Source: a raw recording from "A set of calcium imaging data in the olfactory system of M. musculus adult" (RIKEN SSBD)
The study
The authors use two-photon GCaMP imaging in living adult mice to record sensory neurons, their axon terminals in olfactory bulb glomeruli, and mitral/tufted cells, and compare activity during nasal airflow and during odors at several dilutions.

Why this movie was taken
It is one recording of many, from the odor series. A tracheotomized mouse expressing GCaMP3 (brighter when calcium rises) receives ethyl hexanoate 1:100 for 12 s under artificial sniffing, one cycle per 0.6 s (inferred). The signal is thought to come from mitral/tufted dendrites in glomeruli; odor and dilution are read from the file label. Stimulus times were not recorded; onset near 55 s is inferred from signal timing in sampled trials. Both panels show the same 207 x 32 µm strip. Top: fluorescence (gray). Bottom: dF/F against the mean of 48-53 s: black no change, red +30%, yellow +80%, white +150% or more, blue -25%, cyan -50%. 263 frames, 0.106 s apart, each the mean of 3 scans, cover 48.0 to 75.8 s of an 81 s recording. Blurred; no motion or bleaching correction; detector offset not subtracted.

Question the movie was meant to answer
Does calcium in this strip change around and after the odor exposure, and if so where, when and in which direction?

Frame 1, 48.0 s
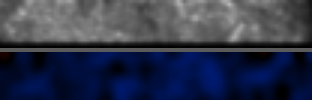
The strip lies in the glomerular layer of a living mouse's olfactory bulb, where sensory axons expressing the same odorant receptor converge on a glomerulus and release glutamate onto mitral and tufted cell dendrites. Depolarized dendrites admit calcium, and GCaMP3 brightens, reporting this bulb output rather than the sensory input, if the signal is mitral/tufted as thought. Periglomerular and short-axon cells, which are unlabelled here, inhibit both the axon terminals and the dendrites, so known responses to odor include suppression as well as excitation. Because the mouse breathes through its trachea, the artificial sniff sets nasal airflow, which can itself drive sensory neurons through their mechanical sensitivity. The experiment asks how strong ethyl hexanoate changes this airflow-driven activity.

At present the dendrites are at rest or in ongoing pre-odor activity, about 7 s before the inferred onset. Resting GCaMP3 fills a fairly continuous neuropil with brighter short processes, probably dendrite segments, and darker gaps that may be cell bodies or vessels; no glomerular border is clear. Calcium signal sits slightly below the reference mean almost everywhere, with no active hotspot. So broad a small dip could be a trough in the sniff cycle or slow drift, and one frame cannot separate these.

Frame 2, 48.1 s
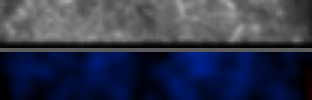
The dendrites stay at their pre-odor level, with no calcium event over this 0.1 s. The shallow dip below the reference mean persists across most of the strip, but its deeper patches have moved, and no process or patch of neuropil has brightened into a response. GCaMP3 signals generally take several tenths of a second to decay, so patches that rearrange this quickly are probably photon noise plus slight tissue movement, not dendrites switching on and off; the bright short process in the right half also looks slightly altered in outline, which fits movement.

The broad dip itself is still unexplained. This interval covers only about a sixth of the inferred sniff cycle, so a trough in airflow-driven activity would look much the same as slow drift. A rise and fall repeating about every 0.6 s would favour airflow.

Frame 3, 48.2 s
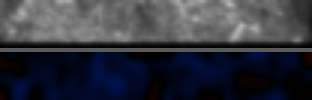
The dendrites are edging back toward their pre-odor mean, without a clear calcium response. The dip has become shallower across most of the strip within 0.1 s, and a few small patches now sit just above the reference. Photon noise should differ from place to place, so a shift shared by much of the strip suggests a common cause, and slow drift alone would not reverse this fast. The start of an airflow-driven rise, with many sensory axons releasing glutamate together, would fit, but so would a small change in focus as the tissue moves. The change is only a few percent, so the next few frames must show whether it continues and repeats with the sniff.

One slightly raised patch overlies the bright short process in the right half and its neighbour. That process also looks sharper, so movement or focus could explain the gain as well as calcium entry.

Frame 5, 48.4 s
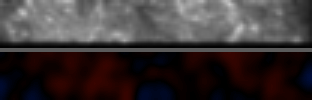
The mitral/tufted dendrites, if they are the source, have moved from just below their pre-odor mean to just above it across much of the strip, a rise of about 9 percentage points in 0.3 s. The rise builds over successive frames in both halves, which argues against pure photon noise and slow drift. A volley of glutamate from airflow-driven sensory axons would fit: trough to crest takes about half of a 0.6 s sniff. The right half levels off about one frame before the left, too small a lead to show that different glomeruli respond with different delays.

Movement is a rival but not a strong one. The tissue has shifted sideways by only about 0.2 µm, too little to raise both halves together. Several small bright processes have sharpened, which a change of focus could do, but calcium entering densely labelled dendrites would also raise their contrast over the neuropil. A patch beside the dark central gap has dipped instead, which could be noise as easily as local inhibition. A fall within the next few tenths of a second, then another rise, would suggest a rhythm; its period would help separate sniff from breathing.

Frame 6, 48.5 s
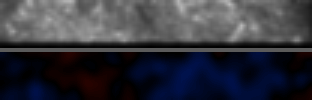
The dendrites in the right half have dropped from about 2% above their pre-odor mean to about 4% below it in 0.1 s, while a patch left of the dark central gap remains a little raised and the left half as a whole is back at its mean. If calcium caused the earlier rise, pumps and buffers are now clearing it. GCaMP3 releases calcium over several tenths of a second, but a fall of about 6 percentage points is small and begins from a tonically bright level, so falling below the mean does not require faster clearance than the indicator allows. A waning airflow-driven glutamate volley therefore remains possible.

Movement does not account for it well: the tissue has shifted sideways by only about 0.1-0.2 µm. The arc of bright processes right of the gap has faded and looks softer, which either a focus change or loss of calcium from those processes would produce. Low-high-low within about 0.5 s is near the inferred sniff period, yet one cycle cannot establish a rhythm.

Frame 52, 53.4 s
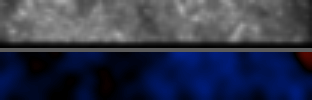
The bulb output is still in its pre-odor state about 1.6 s before the inferred onset: over nearly 5 s the dendrites have neither built up calcium nor settled into lasting suppression. Instead both halves have swung repeatedly around their mean, the right half reaching about 9% above it at 49.5 and 51.9 s and the left about 10% at 50.1 s, with crests recurring roughly every 0.6 s. The right half is now about 8% below its mean, the low phase of this rhythm; it was at -10% at 52.9 s and near +2% at 53.2 s.

The period matches the inferred sniff, so airflow-driven glutamate release is now the better explanation; in other work, airflow alone activates sensory axons in about half of glomeruli and mitral cells projecting to still more of them (PMC13116878). The animal's own breathing could have a similar period, but the tissue wobbles sideways by less than about 0.1 µm. Processes look crisper near each crest and softer in the troughs, as they would if calcium were filling the dendrites, though a small focus change cannot be ruled out. The raised corner at the dim right edge flickers from frame to frame and is probably noise on a weak signal. An odor response must outlast or exceed this swing.

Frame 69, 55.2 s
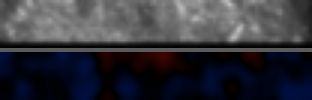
The dendrites show no odor response yet around the inferred onset, but the left half has just had a small event of its own. From 53.7 to 54.4 s its dendrites stayed about 4-9% above their mean, while the right half was mostly 3-6% below. The left half's gain stopped at the dark central gap, so the two sides probably belong to different glomeruli with partly independent input; a brief spontaneous or airflow-driven bout is a reasonable guess. The two halves then fell together by 54.7 s. The right half rose again to about 6% above its mean at 55.0 s, the left barely joined, and both are now 1-2% below.

The swings stay on the 0.6 s rhythm and did not last, so they belong to the pre-odor state. Even if odor has arrived, receptor cells need time to pass through their cAMP cascade, fire and release glutamate, so a lag would be expected. Movement is a poor explanation for opposite changes on the two sides, because the tissue barely shifted; an uneven focus change is still conceivable. The right half leads in this last swing, but over the whole pre-odor period the halves crest almost together, so no fixed order between glomeruli is shown.

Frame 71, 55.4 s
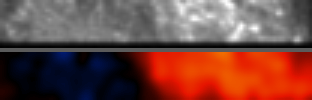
The right half has begun a strong calcium response, most likely the odor response. Within about 0.2 s its dendrites went from near their pre-odor mean to about 13% and then about 36% above it (roughly 25-45% across the tissue), several times larger than the earlier swings. The short processes and the neuropil between them brightened together and kept their positions, so calcium entry explains the change better than movement. Axons of activated sensory neurons are probably releasing glutamate together; in other work, gap junctions and shared glutamate also help synchronize a glomerulus's mitral/tufted dendrites.

The response stops steeply beside the dark central gap, at the border that the left half's small bout hinted at near 54 s. The roughly 100 µm beyond it fits one large glomerulus, or perhaps two neighbours. The left half stays about 2% below its mean, within its usual range, so its receptors may not be engaged yet; suppression is not shown.

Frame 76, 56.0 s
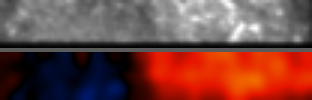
The right half's dendrites are now responding in pulses on a raised baseline, as expected if each sniff carries odor to the receptors. Their calcium peaked at about 55.5 s, near 50% above the pre-odor mean (roughly 35-60% across the tissue), fell to about 25% by 55.9 s, and is rising again now. The interval between the two rises is close to the inferred 0.6 s cycle, so receptor axons are probably releasing glutamate in sniff-locked bursts. Calcium never returned to rest, so firing may continue between sniffs, or GCaMP3 may not release its calcium before the next burst. Inhibition by periglomerular cells could help shape the fall, but this movie cannot show it.

The border beside the dark gap holds and the left half stays about 2% below its mean, which supports glomerulus-specific input. The steepest fall, about 13 percentage points between 55.6 and 55.7 s, removes less than a third of the response in 0.1 s. Since GCaMP3 can lose that much here while the tissue stays in place, the smaller pre-odor falls need no movement either.

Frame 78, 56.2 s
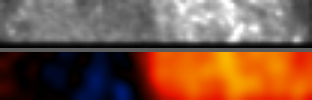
The right half's dendrites have taken in a second pulse of calcium, probably driven by the next odor-laden sniff. The rise was steepest between 56.0 and 56.1 s, and by now it has slowed at about 50% above the pre-odor mean (roughly 40-60% across the tissue), equal to the first peak. If this is the crest, the peaks lie roughly 0.6-0.7 s apart, which strengthens the sniff-locked reading. Because this pulse started from a raised baseline, it added about half as much calcium signal as the first. Incomplete clearance would explain that, and presynaptic inhibition of the receptor axons, known from other work, could contribute.

The gain is largest along a band of bright processes that stay in place, so calcium explains it better than movement. Densely labelled dendrites may simply be less diluted there by unresponsive background. Calcium does not spread past the border: the left half's small, shifting dips remain within its pre-odor range, so suppression is still not shown.

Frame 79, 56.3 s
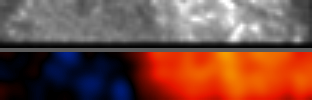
The right half's dendrites have passed the crest of their second calcium pulse and are starting to clear it, which confirms 56.2 s as the approximate peak and keeps the spacing at about 0.6-0.7 s, near one inferred sniff. Their signal has slipped from about 50% to about 42% above the pre-odor mean (roughly 30-50% across the tissue), with the band of bright processes still highest. Losing about a sixth of the response in 0.1 s is a pace GCaMP3 can follow as pumps and buffers lower calcium, so movement is not needed to explain it, and the processes hold their positions. Glutamate release from the receptor axons has probably waned between sniffs, though inhibition could also help end the pulse.

The left half's dendrites still do not join in. Their shallow dips are a little more widespread, averaging about 3% below the mean, which is within the pre-odor range, so lateral inhibition from the active side remains possible but unshown.

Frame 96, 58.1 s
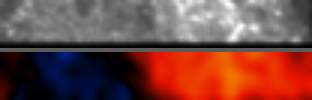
The right half's dendrites keep answering each inferred sniff nearly 3 s into the response, but the pulses have passed their maximum. Their calcium crests grew to about 56% above the pre-odor mean at 56.8 s, then settled at about 50% at 57.3 and 58.0 s, while the troughs fell from about 29% to 22%, so a mild weakening has begun. Receptor input is still strong and sustained. In the latest cycle they bottomed at 57.7 s, climbed within about 0.3 s, and are falling again at about 37%. The crests come every 0.6 s, which supports sniff-locked glutamate bursts over chance movement. The trough stays above rest, probably because calcium clearance or GCaMP3 unbinding is incomplete between bursts.

The left half's dendrites have gone quiet. They stay about 3-5% below their mean, and the 0.6 s swings they showed before odor have shrunk to less than half while the right half pulses strongly. Sniffing and breathing have not stopped, so movement is unlikely to have made the left half's earlier swings; its airflow-driven input has more probably been reduced. Inhibition from the active side or direct inhibition of its receptors by the odor could do this. The small drop in mean level alone would be weak evidence, since bleaching or drift could also lower it.

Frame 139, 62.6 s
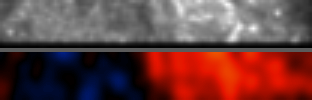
The right half's dendrites still show a calcium pulse with each inferred sniff about 7 s into the response, but the drive is weakening. Their calcium fell from about 32% above the pre-odor mean at 62.1 s to about 10% at 62.4 s, then climbed back to about 27% now. Both crest and trough are well below those around 58 s (about 49% and 22%), and tissue near the far right margin almost reached rest in the trough. If odor is still flowing, receptor neurons are probably adapting, since calcium feedback is known to desensitize their cAMP cascade; habituation after long odor exposure has been traced mainly to such peripheral loss in other work (PMC4585128). Presynaptic inhibition or transmitter depletion could also contribute, and this output signal cannot separate them.

The left half's dendrites returned to their mean by about 59.4 s and now hover around it, about 4% above at 62.1 s and 2% below now, so the early dip did not last. That recovery also argues against bleaching as the main cause of the right half's decline. The tissue has drifted sideways by about 1 µm since 57 s, too slowly and too evenly to make the pulses or the border. The functional border holds.

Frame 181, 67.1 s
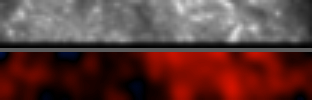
The right half's dendrites still take in calcium with each inferred sniff about 12 s into the response, close to the expected end of odor. From about 14% above the pre-odor mean at 66.7 s they climbed within 0.2 s to about 33%, and they have already fallen to about 17%. Crest and trough are close to those near 62.5 s, so the weakening seen then has levelled off. Partly adapted receptor neurons probably still deliver a burst per sniff; no offset is evident yet.

The left half's dendrites have changed more: they have climbed slowly, from about 2% above their mean around 62-63 s to about 7% in the last second, touching 11% at 66.6 s and easing as the right half rose. Lasting suppression is therefore unlikely. A delayed, weak odor response, recovery from inhibition or returning airflow input is possible. Tissue position has been nearly steady since 63 s, so sideways drift does not explain the climb, though a slow focus change could add to it. The functional border almost disappeared in the right half's trough and returned with its pulse, which fits one side receiving much stronger phasic input.

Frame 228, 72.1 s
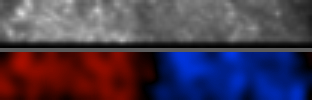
The end of the odor has set off a strong calcium response in the left half's dendrites, the side that stayed quiet during the odor. At about 67.3-67.4 s, where the right half's next pulse was due, the left half rose instead: it passed 20% above the pre-odor mean within 0.3 s, reached about 37% at 68.1 s and held near 34% until 68.8 s. It then decayed over about 2 s to roughly 10-20%, where it still is, with small swings on the 0.6 s rhythm returning. The right half lost its pulses over the same few tenths of a second, fell below its pre-odor mean by 67.6 s, and has stayed about 4-13% under it since, with small rises such as that at 71.7-71.8 s suggesting weak airflow drive.

This is an OFF response confined to one side of the functional border. The left half's airflow rhythm had faded early in the odor, so release from inhibition of its receptor axons or dendrites is a likely cause, with rebound firing or late receptor input as alternatives. OFF responses are rare but known, in about 2% of responding glomerular regions in one mouse study (PMC3578271). The right half's loss probably reflects adapted receptors giving less airflow-driven release, perhaps with afterhyperpolarization or inhibition. Focus tilt is a poor explanation, because the tissue made no matching jump and the same exchange follows odor in three repeat trials at this site.

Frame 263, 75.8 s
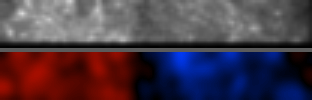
The bulb output has not returned to its pre-odor state almost 9 s after the expected end of odor. The right half's dendrites mostly lie about 8-13% below their pre-odor mean, but they have come back almost to it in brief rises, at 73.5 s and from about 74.0 to 74.8 s, before sinking to about 8-11% below in the last cycles. Recovery is therefore partial and unsteady. Adapted receptors or inhibition could keep airflow-driven input low, with sniffs occasionally getting through. Uniform bleaching is unlikely to be the main cause, since the left half's dendrites remain above their mean.

The left half's response to odor offset is still fading. Its calcium swings between about 5% and 20% above the mean, with crests near 73.0, 74.1 and 74.7 s, and it has just climbed from about 6% at 75.5-75.6 s to 14%. Much of this swing keeps the 0.6 s sniff spacing, and the right half's smaller rises partly coincide, so shared airflow drive fits. Its processes blur in the low phase and sharpen now, as they would if calcium were refilling them, although a slow focus change could contribute to the small remaining offset. The right half's pulses during odor and the left half's rise at its end are both secure responses.

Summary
In each glomerulus, receptor axons excite mitral/tufted dendrites: glutamate depolarizes them, calcium enters, and GCaMP3 brightens. Before odor, both sides of the strip swung by about 5-10% around their mean every 0.6 s. In the right half these swings keep nearly the same phase as the later odor pulses, so nasal airflow probably drives them. From about 55.3 s the right half's dendrites took in calcium in pulses 0.6 s apart, as expected if each sniff delivers odor. Crests averaged about 50% above the pre-odor mean, highest (about 56%) at 56.8 s. They weakened to about 30% by 61.5 s, then levelled off, probably because receptors adapted. Meanwhile the left half's swings faded and its level dipped about 3-5% until about 59 s, then crept up to about 7% by 67 s. When the right half's pulses stopped at about 67.3 s, the left half produced an OFF response: it reached about 37% at 68.1 s, stayed near 34% until 68.8 s, and decayed to about 10-20%. The right half fell below rest by 67.6 s and mostly stayed 5-13% under it, with brief returns near rest at 73.5 s and 74.0-74.8 s.

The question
Answered for this strip. During the inferred odor, calcium rises in sniff-locked pulses across the roughly 100 µm right of the dark central gap. At its end, calcium rises across the roughly 90 µm to the left and falls below rest on the right. The border stays in the same place, which favours separate glomeruli. Three repeat trials at the same site show the same sequence, so chance and focus tilt are unlikely; the tissue drifted sideways by only about 1 µm, slowly. The left half's early dip in mean level is small, but its loss of rhythm during odor also repeats. Stimulus times were not recorded and no odor-free trial was available, so the link to ethyl hexanoate rests on timing and repetition. The small late offsets could include some bleaching or focus change.

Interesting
1. The pre-odor swings share the odor pulses' period and, in each trial, nearly their phase. The left half's swings fade during odor and return afterward, which breathing movement would not do. Airflow probably drives both glomeruli. Confidence: moderate to high. Test: pause or change the sniff rate, with a calcium-insensitive reference label.

2. The left half is quiet during odor and excited at its end. The odor may inhibit its receptors directly, or active neighbours may inhibit it, with rebound on release. In other work, suppressed mitral/tufted calcium nearly always came with suppressed glutamate input (PMC8059884), which favours loss of input over direct inhibition of the dendrites. Confidence: high for the OFF response, low for its cause. Test: image axon terminals or glutamate in this glomerulus, then block GABA receptors locally.

3. The right half's pulses weaken within seconds, yet sniff-locked modulation persists to the end of odor and the tissue then falls below rest. Partial receptor adaptation would explain both, though inhibition could contribute. Confidence: high for the decline, low to moderate for its cause. Test: image axon terminals and dendrites together, then block presynaptic GABA-B receptors.

